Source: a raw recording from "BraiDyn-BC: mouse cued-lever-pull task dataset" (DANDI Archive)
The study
25 water-restricted, head-fixed mice were trained over 15 sessions to pull a lever with the right forelimb within 1 s of a tone and hold it for water. The collection asks how cortex-wide activity relates to movement and to behavioural change during learning.

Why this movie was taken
It is one excerpt among many, not chosen for its content: training day 6, female VGluT1-Cre::Ai162 mouse VG1-GC#130, awake. GCaMP6s in excitatory neurons reports population calcium, not single cells, through the intact skull. Left panel: blue-excited fluorescence. Right panel: blue minus violet dF/F against each pixel's 25th percentile in this clip, -6.1% (black) to +28.5% (white); some blood-flow signal may remain on vessels. Olfactory bulbs at top, visual cortex at bottom, left hemisphere on the left. 199 frames, 0 to 59.4 s, about 0.3 s apart, each averaging 9 raw frames, so faster events are blurred. Scale not recorded. Tones (0.2 s): 3.9, 10.1, 21.5, 28.3, 32.9, 37.8, 44.0, 48.2, 53.0 s (missed) and 15.0 s (successful pull; no water-drop time listed). Main lever pulls: 5.1-6.1, 15.6-17.1, 23.5-24.6, 39.4-40.2, 54.3-55.5 s. Licks: 5.3, 13.5-13.7, 15.2, 23.1-23.6, 53.8-54.3 s. Load-sensor movement highest: 16-20, 24-26, 38-42, 54-56 s.

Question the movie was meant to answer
Where and when does cortical activity change, and how do changes relate in time to tones, pulls, licks and body movement?

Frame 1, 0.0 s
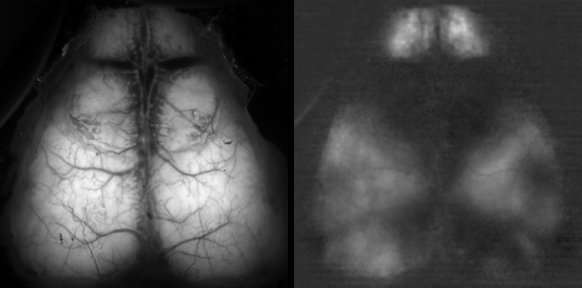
The dorsal cortex of an awake mouse works here as one connected sheet: frontal motor areas drive the forelimb and tongue, somatosensory areas behind and lateral to them receive touch and body-position signals through the thalamus, and visual and retrosplenial areas lie at the back. Long-range excitatory axons, including callosal fibres, link areas and hemispheres. When excitatory neurons fire, calcium enters and GCaMP6s brightens, then decays over about a second, so each point sums many cell bodies and much neuropil. The experiment asks how this sheet behaves when a thirsty, partly trained mouse hears a tone and must pull a lever for water.

Now, nearly 4 s before the first tone, the cortex is already unevenly active. Both olfactory bulbs stand about 15% above their baseline, perhaps driven by sniffing, though breathing is not recorded here. Somatosensory and neighbouring parietal cortex is raised by about 10% in both hemispheres, whereas medial frontal motor and midline retrosplenial cortex sit near or slightly below baseline. Left visual cortex is more active than right. A brief lever movement is listed at 0.1-0.3 s, so forelimb or body movement may contribute, but the signal is already large and some is probably left from an event before the clip. Thin dark lines along veins are probably residual blood absorption.

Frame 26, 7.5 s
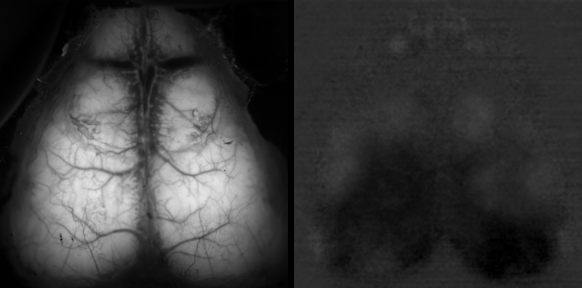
The cortex cycles through distinct network states around a late, unrewarded pull. Visual cortex activates first on both sides, about 19% on the left against 9% on the right, then quietens as medial frontal motor areas rise together. That frontal rise is visible by 2.7 s, before the 3.9 s tone, so the tone did not start it; it may reflect spontaneous activity or motor preparation. After the tone, retrosplenial and lateral, probably whisker, cortex climb as well, reaching about 10% by 4.8 s, before the lever moves; hearing the tone or preparing to move could each contribute.

From 5.1 s, as the pull begins just after the 1 s window, activity spreads across both hemispheres and the olfactory bulbs, as widespread movement and arousal signals would produce. Bright veins at onset suggest blood-flow or motion residue inflates some of it. At 6.3 s, just after the pull, somatosensory and parietal cortex and the bulbs stay high while frontal cortex is low. This nearly repeats the opening pattern, so it is a recurring state, perhaps linked to body feedback and sniffing; the lever also moved briefly at the opening, so movement may belong to both.

By 7.5 s posterior cortex has fallen below baseline, deepest in right visual cortex, probably through reduced firing, though delayed blood inflow could contribute.

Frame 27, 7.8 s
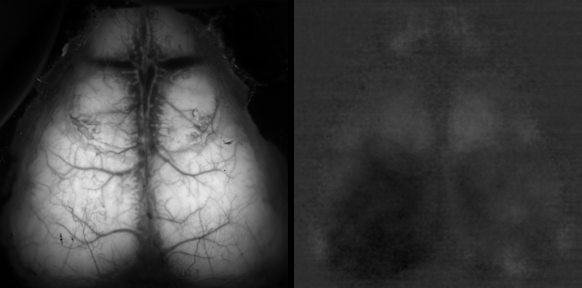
Activity returns to the right posterior cortex while the left stays suppressed, so the two hemispheres briefly part company. Right visual cortex, the deepest trough at 7.5 s, climbs back close to baseline in a single 0.3 s step, with a small focus at its posterior edge slightly above it. GCaMP6s can rise this fast when excitatory neurons resume firing, whereas blood volume usually changes over a second or more. Slow blood inflow is therefore unlikely to explain most of the earlier right visual dip. Left parietal and visual cortex remains below baseline and deepens in places, as expected if its neurons are still quiet and residual calcium is being cleared.

Medial frontal motor areas rise modestly on both sides, slightly more on the right, suggesting coordination through callosal or shared thalamic input. No tone, pull or lick is listed here, and the next tone is over 2 s away, so this shift is probably spontaneous or tied to an unrecorded movement.

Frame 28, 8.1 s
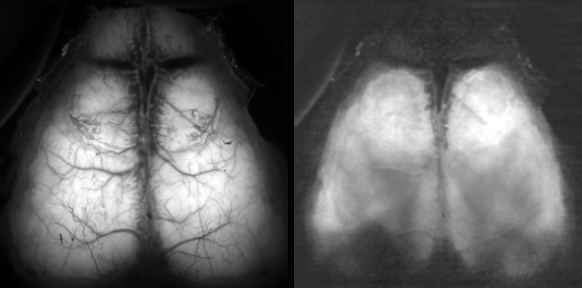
Excitatory neurons across much of the dorsal cortex fire almost together, ending the split between hemispheres. Frontal motor areas jump from slightly above baseline to about 24% within one 0.3 s step, the strongest signal in the cortex. Right lateral frontal cortex reaches the top of the display range, so its true peak may be higher. Lateral sensory cortex and a midline strip, probably retrosplenial, rise too. Central somatosensory-parietal cortex rises less, by about 11-19%, and much of visual cortex recovers only to near baseline.

The bilateral pattern suggests shared thalamic or arousal drive plus callosal coupling. The olfactory bulbs stay near baseline, unlike during the 5.1 s pull, which argues against a uniform light change. Skull edges light up only in proportion to nearby frontal cortex while the tissue stays in register, so they carry light scattered from active cortex rather than showing lateral movement.

No tone, pull or lick is listed, so an unrecorded movement or spontaneous burst is likely. Large, brief, bilaterally symmetric events, strongest in frontal and somatomotor cortex, also occur in some GCaMP6 lines as interictal-like discharges (PMC5604087), which this frame cannot exclude.

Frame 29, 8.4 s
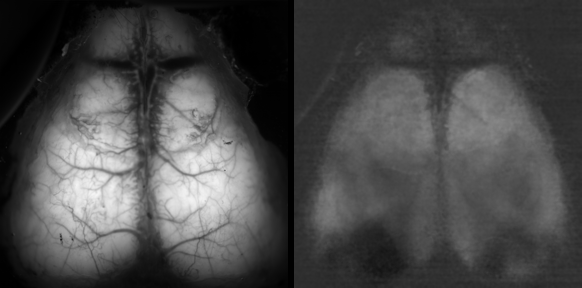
The synchronous burst collapses almost as fast as it arose. Frontal motor cortex falls from about 24% to 9% in 0.3 s but stays moderately raised on both sides, and the right lateral focus no longer stands out. The excitatory neurons have probably stopped firing together, leaving residual calcium or weaker ongoing activity. This fall is faster than the average GCaMP6s half-decay of roughly 0.4-0.65 s measured in single cells of transgenic mice (PMC4177405), so the burst itself was probably very short, and reduced background firing or incoming blood may be steepening the drop.

The underlying regional pattern survives: frontal, lateral sensory (strongest on the left) and retrosplenial cortex remain above baseline, with central parietal cortex lower. Left visual cortex drops below baseline again, while a small right posterior focus stays slightly raised, so the hemispheric difference returns.

With no tone, pull or lick listed, a brief unrecorded twitch remains plausible. The brevity and bilateral symmetry also fit an interictal-like discharge, and calcium imaging alone cannot choose between them.

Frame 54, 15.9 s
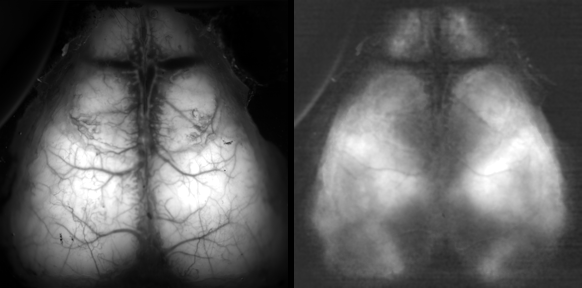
The cortex swings from near-silence into two successive body-movement surges, the second leading into the successful pull. By 9.0-9.6 s frontal and lateral cortex has fallen well below baseline. Pauses in firing can follow synchronous bursts, though delayed blood inflow may deepen this dip. At 10.8-11.4 s, after the missed 10.1 s tone, visual, retrosplenial and some medial frontal cortex are active while somatosensory cortex stays quiet.

With the 13.5-13.7 s licks, somatosensory and lateral cortex surges on both sides, reaching about 27% by 14.1 s with the lever untouched; bright veins at its onset warn of blood-flow or motion residue. This surge has halved by the 15.0 s tone, while the bulbs stay raised. A second surge starts at 15.3 s, after the tone and a 15.2 s lick but before the lever moves at 15.6 s, so tone, licking and motor preparation may all feed it. At 15.9 s the somatosensory signal nears the display ceiling and lateral frontal cortex joins, while medial frontal and retrosplenial areas rise less. A right-forelimb command alone should favour the left hemisphere, yet the right is at least as strong, so whole-body movement, touch feedback and arousal probably contribute. One hit and one miss cannot show that this state promotes success.

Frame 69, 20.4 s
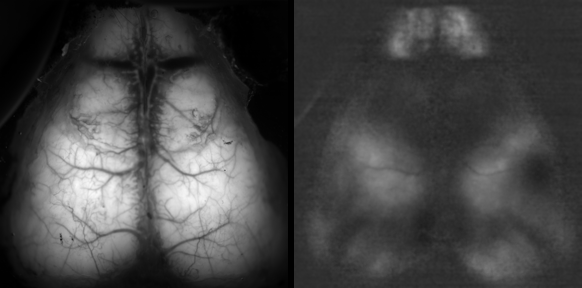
The cortex passes from pull onset into a sustained body-feedback state, then quietens as the mouse settles. Lateral frontal cortex loses most of its signal by 16.8 s, while the lever is still held, so this broad activation fits pull initiation or a postural adjustment better than holding. Somatosensory-parietal cortex declines more slowly and stays raised on both sides through the 16-20 s of strong load-sensor movement, as continuing touch and limb-position input would produce.

The olfactory bulbs follow their own course, reaching the display ceiling around 17.4-18.9 s as somatosensory signal declines. Their VGluT1-expressing mitral and tufted cells may be responding to vigorous sniffing, though blood-flow residue could contribute. No licks are listed here, so drinking cannot be confirmed. Visual cortex rises modestly on both sides from 17.4 s, perhaps through arousal.

By 20.4 s frontal cortex is near baseline and the bulbs have dimmed. A patch of right lateral somatosensory cortex, probably whisker-related, falls below baseline while its left counterpart does not, suggesting a local drop in firing or sensory drive.

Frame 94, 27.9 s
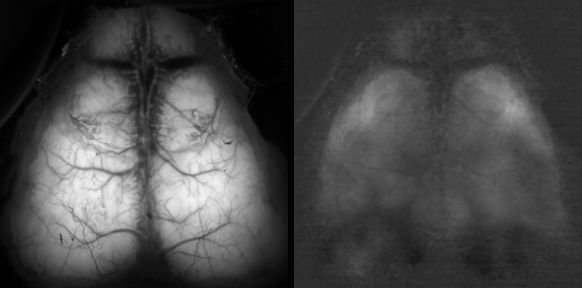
The cortex repeats its body-movement cycle around a late, unrewarded pull. The earlier somatosensory state fades through the 21.5 s tone. At 22.2 s, 0.7 s after that missed tone, paired lateral somatosensory cortex, probably whisker-related, and frontal patches flash to about 7-15% and fade within about 0.6 s, perhaps a short whisking bout or a response to the tone; one trial cannot say. By 22.8 s most areas are near baseline, with only retrosplenial cortex modestly raised.

Activity spreads from 23.1 s, with the licks and before the 23.5 s pull. By 24.0 s both hemispheres and the bulbs are strongly active. A lateral frontal-somatosensory strip is stronger on the left, but limb somatosensory cortex is at least as strong on the right, so right-forelimb drive alone does not explain it; licking and posture probably recruit both sides. This resembles the rewarded pull, so water is not needed to evoke it. By 25.5 s activity has contracted to medial somatosensory-parietal cortex and the bulbs.

At 26.1-26.7 s lateral somatosensory cortex falls far below baseline on both sides while the medial patches persist. The right-sided dip at 20.4 s looks like a weaker version. Whisking may have stopped, but delayed blood inflow could contribute. By 27.9 s that area has recovered and frontal cortex rises bilaterally, before the 28.3 s tone, so the tone did not cause it.

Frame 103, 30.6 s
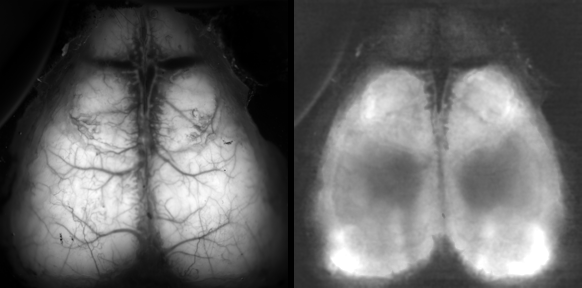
The cortex misses the 28.3 s tone, then passes from a stepwise frontal build-up into an abrupt, near-global burst. By 28.8 s the earlier frontal rise has only partly subsided and weak patches appear in lateral and parietal cortex; the lateral ones may include a tone response near auditory cortex, but one trial cannot establish that. At 29.4 s lateral frontal cortex doubles to about 20% on both sides and holds there to 30.0 s with anterior somatosensory cortex, while posterior cortex quietens, perhaps reflecting orofacial or postural activity, yet no lick or pull is listed.

Within the next 0.6 s frontal, retrosplenial and visual cortex surge together, retrosplenial and visual cortex from near zero to about 18-24%, and posterolateral visual cortex reaches the display ceiling. Central somatosensory-parietal cortex rises only slightly. This sparing and the weakly raised bulbs argue against a uniform light change, and the speed argues against blood flow. The 8.1 s burst peaked frontally and spared visual cortex instead, while central somatosensory cortex joined it, so the two bursts recruit different posterior areas. Shared thalamic or arousal drive probably recruits these areas, though an interictal-like discharge remains possible.

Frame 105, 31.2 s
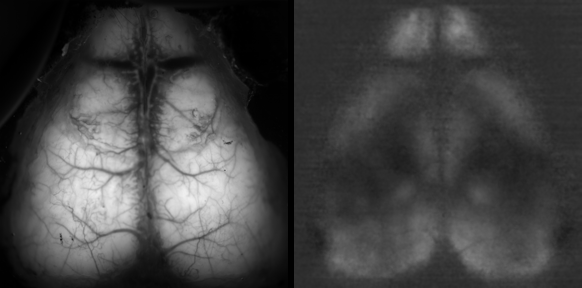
The synchronous burst ends within 0.6 s, and separate regional activity takes its place. Frontal and visual cortex lose more than half of their signal in the first 0.3 s, then fall further to modestly raised levels. As after 8.1 s, this is quicker than the average GCaMP6s decay, so the neurons probably fired together only briefly.

The olfactory bulbs move the opposite way, brightening from about 5% to 10% as the cortex dims, so they are under separate drive, perhaps sniffing. Small paired parietal or trunk-somatosensory foci, stronger on the right, emerge within the region the burst spared and persist as lateral somatosensory cortex returns to baseline and its surroundings sink slightly below. Local body-related input or residual calcium could sustain them, while reduced firing probably explains the surrounding dip.

No tone, pull or lick is listed here. The fast bilateral collapse fits either a brief movement or an interictal-like discharge, and does not separate them.

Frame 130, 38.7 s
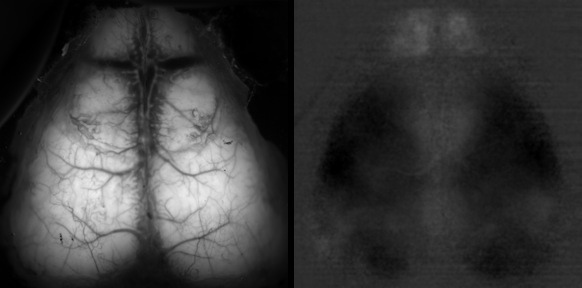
Excitatory neurons twice fire in a strong frontal burst and then fall quiet, so the 32.9 s and 37.8 s tones land on a network already in transition. At 32.1 s frontal cortex and a lateral, perhaps orofacial and whisker, strip surge to about 17-24% on both sides while medial somatosensory-parietal, retrosplenial and visual cortex stay near baseline. By 33.3 s lateral frontal cortex is far below baseline. At 33.6 s, 0.7 s after the missed tone, retrosplenial cortex jumps from zero to about 9%, joined by weaker medial frontal activity that outlasts it to about 35 s, perhaps as premotor or tone-related activity, though no pull follows.

A smaller frontal burst, about 14%, comes at 35.4 s, followed by retrosplenial and visual cortex, then lateral and visual activity strongest on the left at 36.3 s. The second strong burst peaks at 37.2 s, near 26% in lateral frontal cortex, with retrosplenial and visual cortex joining and central somatosensory-parietal cortex again spared; it is over before the 37.8 s tone. By 38.4 s nearly the whole cortex lies below baseline, and at 38.7 s frontolateral and parts of visual cortex remain suppressed while the bulbs stay slightly raised. Recurrent inhibition or synaptic depletion may silence neurons after each burst, with delayed blood inflow deepening the dip. This repetition suggests a recurring network event.

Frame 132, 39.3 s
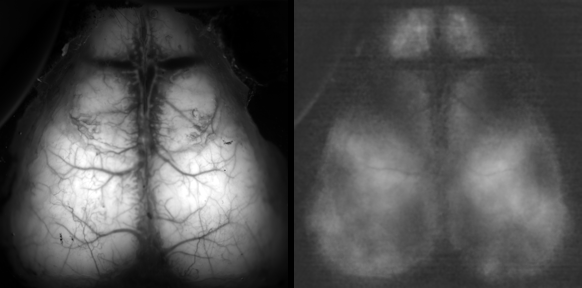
Excitatory neurons in somatosensory-parietal cortex leave their suppressed state within 0.3 s and enter the body-movement state just ahead of the late 39.4 s pull. At 39.0 s activity rises on both sides, with a right posterolateral focus, perhaps higher visual or auditory cortex. By 39.3 s it is concentrated in paired somatosensory-parietal areas, with weaker lateral visual activity, while lateral frontal cortex has only returned to near baseline. Bright veins at 39.0 s suggest motion or blood-flow residue, but they fade as the regional signal strengthens.

This pattern nearly inverts the 32.1 and 37.2 s frontal bursts, which spared central somatosensory cortex, so different inputs probably drive the two states. The load sensor, summed over 38-40 s, shows raised movement without giving its start, so touch and limb-position signals or motor preparation could both be acting, with the brightening bulbs perhaps reflecting sniffing. The onset precedes the listed pull, so lever feedback did not start it. In other lever-pull work, limb somatosensory cortex predicts upcoming pulls before the lever moves (PMC9671502). Such a rapid recovery also makes slow blood inflow a weaker explanation for the 38.7 s dip than I allowed.

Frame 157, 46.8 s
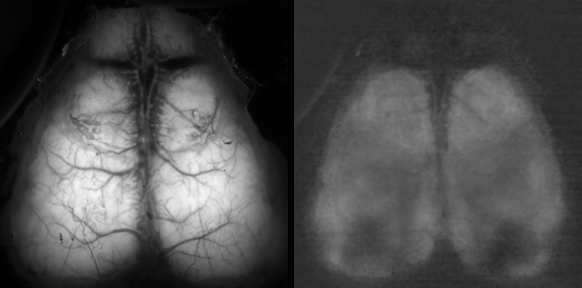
The cortex's body-feedback state peaks as the unrewarded pull ends, then gives way to two frontal bursts with separate regional states between them. At 40.5 s somatosensory-parietal cortex, paired posterolateral visual foci and the bulbs are strongly active, with lateral frontal cortex near baseline. By 41.7 s only medial parietal or trunk-somatosensory patches stay clearly raised, as sensory input from the pull fades.

At 42.3 s, with no tone, pull or lick listed, lateral frontal cortex on both sides jumps to about 28%, filling the display range, with a lateral orofacial-whisker strip stronger on the right. Central somatosensory and visual cortex stay low and the bulbs dip slightly. The burst halves within 0.3-0.6 s, so an unrecorded orofacial movement or a spontaneous or interictal-like discharge is possible.

At 43.2-43.5 s probable whisker cortex is suppressed, more on the right, while visual cortex is active. By 44.4 s, just after the missed 44.0 s tone, this reverses: whisker cortex rises, strongest on the left, with paired medial frontal patches, perhaps reflecting whisking. One trial cannot link this to the tone. Visual cortex falls well below baseline by 45.3-45.6 s. A broader burst starts at 46.2 s, before the 48.2 s tone, and peaks at 46.5 s near 20%; unlike at 42.3 s it includes somatosensory and retrosplenial cortex. By 46.8 s it has lost about half its signal, with central visual cortex near baseline.

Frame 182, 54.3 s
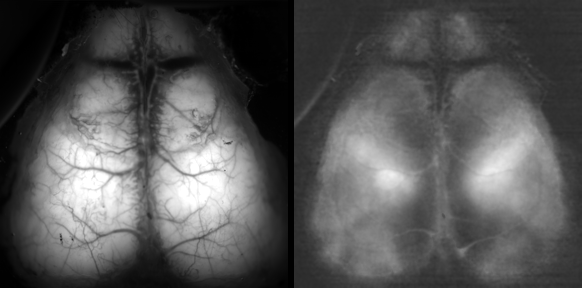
The cortex passes through two brief bursts, a midline state between them and deep frontal quiet before body-movement activity around another late pull. At 47.7 s frontal cortex bursts to about 12-19% on both sides with central somatosensory cortex less involved, so the 48.2 s tone falls on a collapsing network. At 49.2-49.5 s, after that missed tone, retrosplenial cortex reaches about 15%, with medial frontal and posterolateral cortex active on both sides, while lateral frontal and central somatosensory cortex and the bulbs are low. Similar patterns followed the missed 10.1 and 32.9 s tones by about 0.5-1.5 s, so a tone-related contribution is plausible. Not every missed tone shows it, and spontaneous cycling remains possible.

The midline activity fades by about 50.4 s. Visual cortex brightens at 51.0 s, and at 51.3 s nearly all of the dorsal cortex fires together, frontal and retrosplenial areas reaching about 17%, before falling to low levels by 51.9 s. Frontolateral cortex is then suppressed from 52.2 s, deepest at 52.5 s, so this dip precedes the 53.0 s tone and probably follows the burst. A similar dip preceded the 39.4 s pull, but others led to none.

Somatosensory cortex rises from 54.0 s, with the licks and before the lever moves. By 54.3 s, at pull onset, it nears the display ceiling in both hemispheres, with lateral frontal cortex and bulbs raised. Licking, posture and touch probably recruit both sides; bright veins suggest some blood-flow or motion residue.

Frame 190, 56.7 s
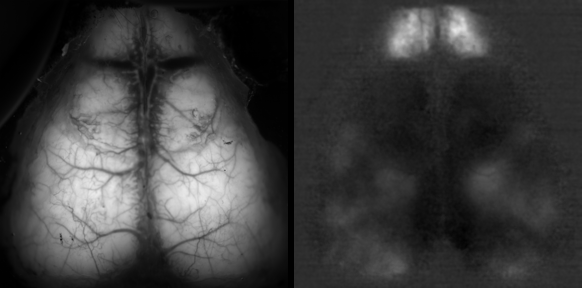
The cortex moves from pull onset through sustained body feedback into quiet as the pull and movement end. At 54.6 s paired somatosensory-parietal areas strengthen, most on the right, while the bright veins vanish, so vascular or motion residue explains less of this activation than I allowed at 54.3 s. By 55.2 s frontal cortex has faded but somatosensory cortex holds and visual cortex climbs, more on the left, perhaps through arousal. As in the rewarded trial, frontal activity again ends before the lever is released.

Cortical signal begins to fall by 55.8 s, just after the pull ends, and drops steeply by 56.4 s, probably as sensory drive stops and calcium clears. At 56.7 s frontal and retrosplenial cortex are below baseline, where delayed blood inflow may add to reduced firing; weak medial parietal or trunk-somatosensory patches and posterior visual foci remain. The bulbs brighten sharply by 55.2 s and outlast the cortex, supporting a separate drive such as sniffing. No licks are listed here, so ongoing drinking need not sustain them.

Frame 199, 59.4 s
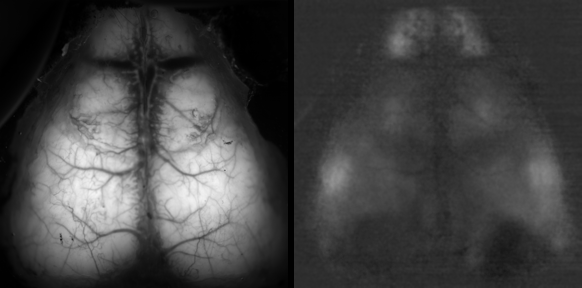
After the movement, the cortex passes through staggered regional quiet and then re-enters a probable whisker-frontal state. With midline cortex already low, visual cortex falls next, the right ahead of the left, and stays deeply suppressed from about 57.6 to 58.8 s. Probable whisker cortex plunges on both sides at 58.2 s while medial parietal patches hold at baseline, as after the 23.5 s pull. It recovers to near baseline within 0.3 s, so reduced firing explains that dip better than slow blood inflow, which could still deepen the longer visual one. The bulbs fade below baseline by 58.2 s, so their separate drive has ended too.

From 59.1 s whisker cortex and the bulbs rise together, with weaker paired frontal patches, and by 59.4 s whisker cortex is about 10% above baseline. In rodents whisking and sniffing are often coupled, so a new bout is plausible, though neither was recorded. The whisker-frontal part of this pattern resembles 22.2 and 44.4 s, which followed tones; no tone or lick is listed here, so a tone is not needed to evoke it. A lever contact is listed at 59.4 s, so the pattern may also belong to the start of another movement.

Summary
The dorsal cortex works as a coupled sheet: thalamic, arousal and callosal inputs probably recruit matching excitatory populations in both hemispheres, and GCaMP6s reports their summed calcium. Over the minute it moved among recurring states. In a body-movement state, somatosensory-parietal cortex rose on both sides around all five main pulls (5.4, 15.9, 24.0, 39.3-40.5, 54.3-54.6 s), often with lateral frontal cortex near onset. Somatosensory activity outlasted frontal activity, as continuing touch and limb-position input would produce. It was equally strong at 14.1 s, after licks with no lever movement, so pulling is not required.

In a second state, frontal cortex burst to about 13-28% on both sides and mostly collapsed within 0.3-0.6 s (8.1, 30.6, 32.1, 37.2, 42.3, 46.5, 47.7, 51.3 s). Medial somatosensory-parietal cortex was largely spared in five of these, but joined at 8.1, 46.5 and 51.3 s. Regional quiet followed most bursts and some pulls. The olfactory bulbs brightened with movement but kept their own time course. Probable whisker cortex and weak frontal patches were active together at 22.2, 44.4 and 59.4 s.

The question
The movie answers it partly. The clearest relation is with pulls, licks and body movement: somatosensory-parietal cortex and usually the bulbs rise near them. Activity can precede the lever movement (15.3, 39.0, 54.0 s), so lever feedback is not its only source. Licks overlap with most pulls and cannot be separated. Limb somatosensory cortex was as strong on the right as on the left, so a right-forelimb command alone does not explain it. Body load is known only as 2 s means, too coarse to order against cortex.

Tone relations are weak. Midline activity followed some missed tones (3.9, 10.1, 32.9, 48.2 s), but not all, and tone times shifted around the clip gave average retrosplenial rises as large about one time in ten. None of the eight bursts began within a second after a listed tone. One success cannot reveal learning or reward effects, 0.3 s averaging blurs order, and blood-flow residue remains, most visibly as bright veins when movements begin.

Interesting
1. Brief, bilateral frontal bursts recur about eight times a minute. They could be unrecorded movements, arousal events or interictal-like discharges. I am confident that they are cortical signal: the tissue does not shift, and skull edges brighten only in proportion to frontal cortex. Their cause is open. Their symmetry, frontal weighting and rate resemble epileptiform events in some GCaMP6 lines, but a VGluT1-Cre line had none in seven mice and this reporter was not among those tested (PMC5604087). Similar bursts occur in this mouse on other days and in another mouse, where most fell within 0.4 s of a lick, which favours movement. Raw-rate frames, face video and electrical recording would separate these.

2. Probable whisker cortex dips about 2-3 s after several pulls end (26.1-26.7, 43.5, 58.2 s; weaker on the right at 20.4 s), while medial parietal patches hold or stay raised. Equally deep but broader dips follow bursts (9.3, 38.4, 48.9, 52.5 s), and the 43.5 s dip also follows one, so the timing is not specific to pulls. This could mark whisking stopping or active suppression. My confidence is moderate for the pattern, low for the mechanism. Whisker video, sensory mapping and averaging across many pulls would test it.

3. The bulbs follow a separate drive: they stay dim in the 30.6 s burst, brighten as it ends, and outlast cortex after 55.2 s. Sniffing is plausible. My confidence is fairly high for the dissociation, low for sniffing. Nasal airflow recording with haemodynamic controls would test it.

